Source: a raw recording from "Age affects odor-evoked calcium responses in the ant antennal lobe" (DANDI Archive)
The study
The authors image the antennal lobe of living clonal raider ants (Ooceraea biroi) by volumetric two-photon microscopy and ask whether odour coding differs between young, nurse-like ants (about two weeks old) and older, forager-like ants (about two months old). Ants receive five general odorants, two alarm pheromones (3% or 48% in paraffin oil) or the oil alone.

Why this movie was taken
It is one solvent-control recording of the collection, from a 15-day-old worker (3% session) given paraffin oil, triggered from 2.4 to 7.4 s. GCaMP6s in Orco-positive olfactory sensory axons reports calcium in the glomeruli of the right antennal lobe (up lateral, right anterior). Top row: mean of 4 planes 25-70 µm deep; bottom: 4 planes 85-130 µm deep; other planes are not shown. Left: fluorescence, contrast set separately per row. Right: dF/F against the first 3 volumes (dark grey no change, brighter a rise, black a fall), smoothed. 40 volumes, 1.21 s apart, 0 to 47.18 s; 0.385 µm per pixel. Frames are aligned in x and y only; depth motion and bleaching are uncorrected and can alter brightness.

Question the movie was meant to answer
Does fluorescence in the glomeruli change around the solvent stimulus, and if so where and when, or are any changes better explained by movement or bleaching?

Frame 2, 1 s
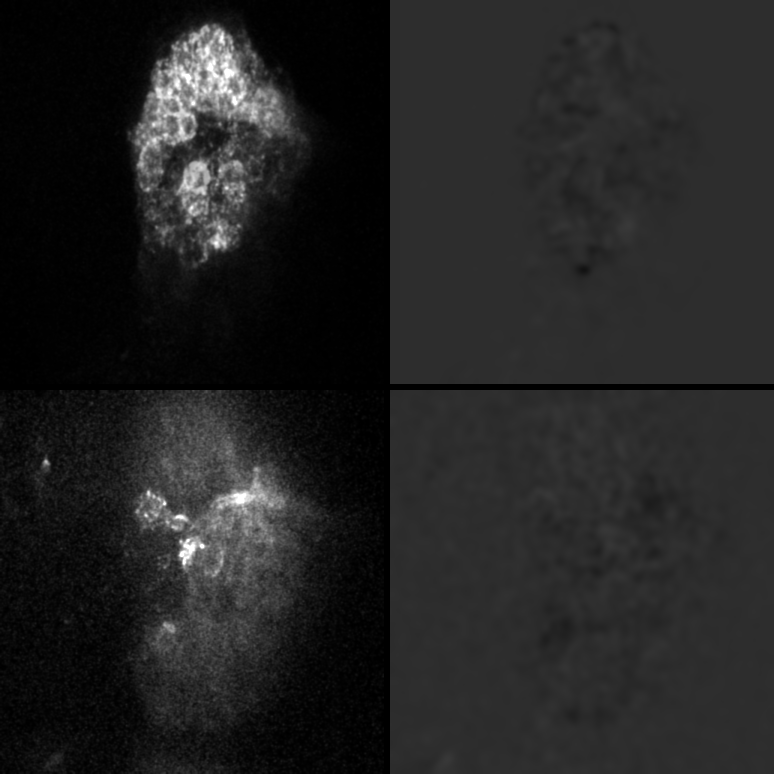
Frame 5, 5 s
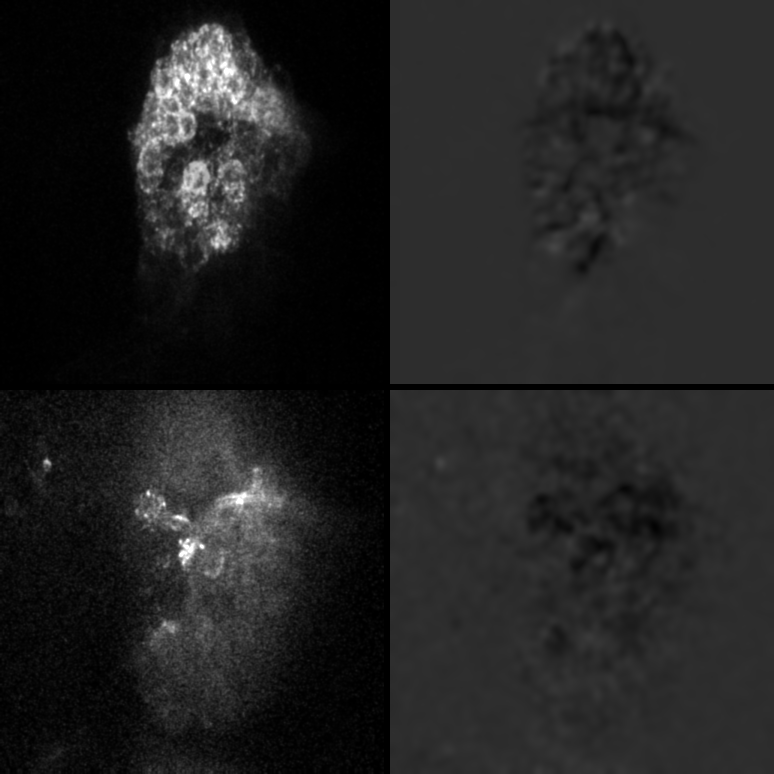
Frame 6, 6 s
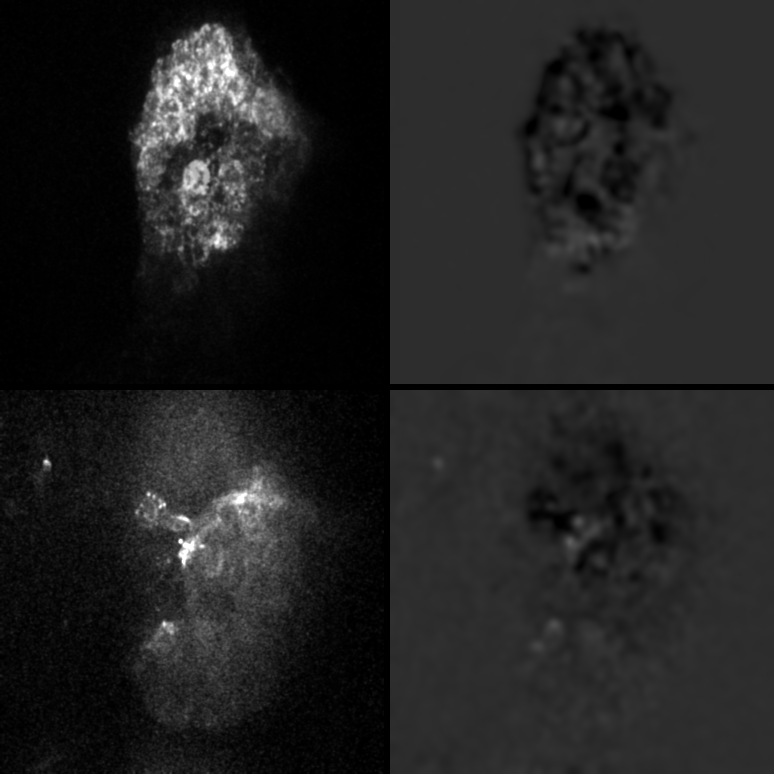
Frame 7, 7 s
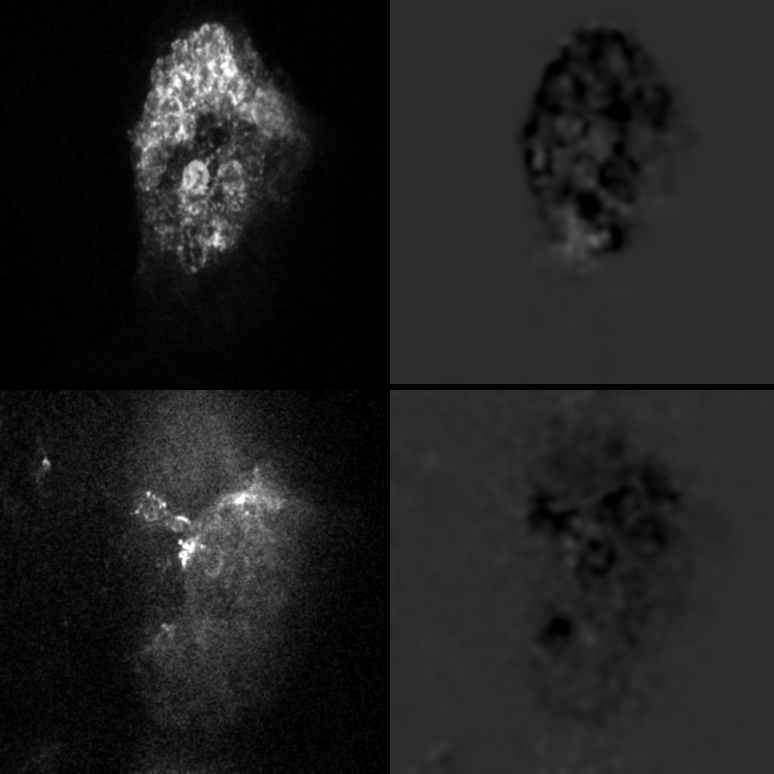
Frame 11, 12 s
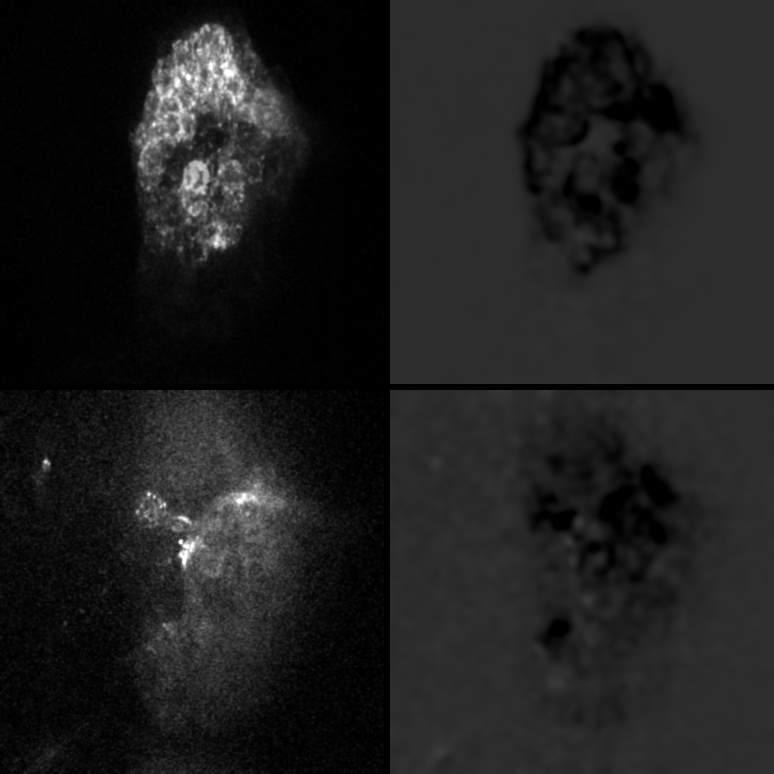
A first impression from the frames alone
At 8 s the shallow outlines return but brightness does not. Seen: the mottled changes shrink at 8 s and shallow glomeruli look close to their starting form, yet the lobe remains evenly dimmer, about 13% by the notes. The deep posteromedial glomerulus nearly returns in the same volume and is lost by 10 s. Inference: this volume best separates position from signal. The leftover dimming could be early bleaching, a small residual depth offset, lower resting calcium or presynaptic inhibition started during the solvent or air-flow change. The fall began at 5 s, after brightness had held at 4 s, which is not the simplest bleaching course.

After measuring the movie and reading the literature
Dimming after solvent: probably fade plus movement
In one ant given only solvent, the smell centre briefly returns to its starting shape yet stays about 12% dimmer; fluorescence fade combined with brain movement is the likeliest cause, but this recording fell later and faster than most others, and the cause could not be tested directly.

What could not be tested comes first. Separating bleaching from calcium needs unstimulated trials, a calcium-insensitive channel and full depth registration; none was available. One comparison also went against a simple fade: shallow brightness fell 4.9-7.3% over the first four volumes in 4 of 5 other movies, but only 1% here, and then fell 13.4% by frame 8, more than the 2.8-7.4% of the four movies without a strong response.

The observation itself stands. Structural correlation with baseline drops to .948 at frame 7 and rebounds to .985 at frame 8, while brightness stays at .868 and .870. Frame 10, skipped in the sheets the reader saw, matches equally well (.986, brightness .876). In both, 40 of 40 tiles are below baseline, and dim and bright pixels lose similar fractions. The deep posteromedial spot adds little: it recovers at frame 8, but swung from 1.36 to .72 during baseline and is low at frame 10.

Position error alone is unlikely to be enough. Early pairs of well-matched volumes differ by 12-13%, but there are only two; 66 late pairs differ by at most 7.8%. Frame 4 is less well matched to frames 8 and 10 (.965, .971), so part of the apparent hold may itself be positional.

I favour fluorescence fade plus movement, at about 0.6. For it, shallow fade precedes odour arrival in most other movies, this movie's deep row falls from the start, and with image-shape terms a step at frame 5 adds nothing. Against it, the deep row rises early in 5 of 5 other movies; without shape terms a -.062 step at frame 5 helps modestly; and the shape terms drift with time.

Inhibition triggered by solvent or valve switching remains possible but weak. Oil ant C favours a small step at frame 5 (-.029), yet the same ant's two odour trials give positive steps, and this movie favours a step at frames 14-15, where nothing happened. Air inhibits particular honeybee glomeruli, unlike this uniform loss.

Processing could contribute: only four-plane means 15 um apart, aligned in x and y, are shown, so depth motion is averaged in. The dF/F baseline of three moving volumes exaggerates mottling, but raw fluorescence also dims. Outside the lobe, background fell about 10-15% too, so detector or laser drift is not excluded.

The source text I read mentions neither bleaching nor this dimming; figures and supplements were unavailable. The nearest opened paper corrects Drosophila sensory-axon imaging for rapid and slow bleaching. Nothing new is established beyond one unexplained late onset.

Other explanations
(a) Residual depth or shape change as main cause of the 12%: late-pair maximum 7.8% and uniform tiles argue against; only 2 tight early pairs and no individual planes argue for caution; frame 4 is not tightly matched to 8 or 10; 0.2. (b) Presynaptic inhibition or lower resting calcium started by solvent or valve switching: timing permits it (48% isopropanol response also starts at frame 5). For it: the large late fall here, the -.062 step without shape terms, and oil ant C, where with three shape components frame 5 is the best onset (step -.029, SSE ratio .85). Against: with shape terms the step here is 0; in the same ant's two odour trials the step is positive (+.027, +.033); in this movie frame 14 or 15 gives a better step at every setting but has no event (SSE ratio .65-.75); 0.1. (c) Calcium relaxing after laser onset, independent of stimulus: not separable; 0.1. (d) Display scaling, saturation or repeated frames: about 1% saturated pixels, which would understate the loss; no repeats; change-panel zero constant; rejected.

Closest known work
Nearest, PMC4994068 (opened): Drosophila sensory-axon optical imaging corrected by a double exponential for rapid and slow photobleaching; same kind of early fade, different species. PMC5960692 (opened): Drosophila antennal-lobe traces corrected by subtracting an exponential for bleaching. PMC7318612 (opened): axial shifts of microns alter two-photon intensity, mouse cortex. PMC12214772 (opened): brain motion and bleaching both alter Drosophila larva signal. PMC8691435 (opened): air alone inhibits some honeybee glomeruli and excites others; makes rival (b) plausible, but glomerulus-specific, not uniform. Hart et al. 2023 (PMC10334690) is not in the open collection, not read. Left as new: nothing established; only the unexplained late start of the fall in one trial.

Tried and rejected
Earlier version compared other movies at 8.5 s with their best-matching baseline volume (.925, .907, .903, .979); those matches are loose in the same ant and oil C (.94-.96), and no other movie has an early pair at >= .98, so I no longer call them position-matched. At >= .97: oil C n=4, median -6.9%; oil B n=2, -7.1%; propionic n=1, -4.8%; isopropanol 3% n=0; this movie n=7, -13.1% (log ratios). Bright deep dot as laser reference: too noisy, 0.8-1.5. Fixed background outside the lobe fell about 10-15% in both rows: scattered light or laser/detector drift, undecided. Far-background trace in a check: chosen from frames 3-4, so their dip is a selection effect; discarded. Posteromedial spot against shape components: not significant after detrending (p .2-.3). Same-ant baselines 1489, 802, 1557: trial order unknown, so recovery between trials is untestable.

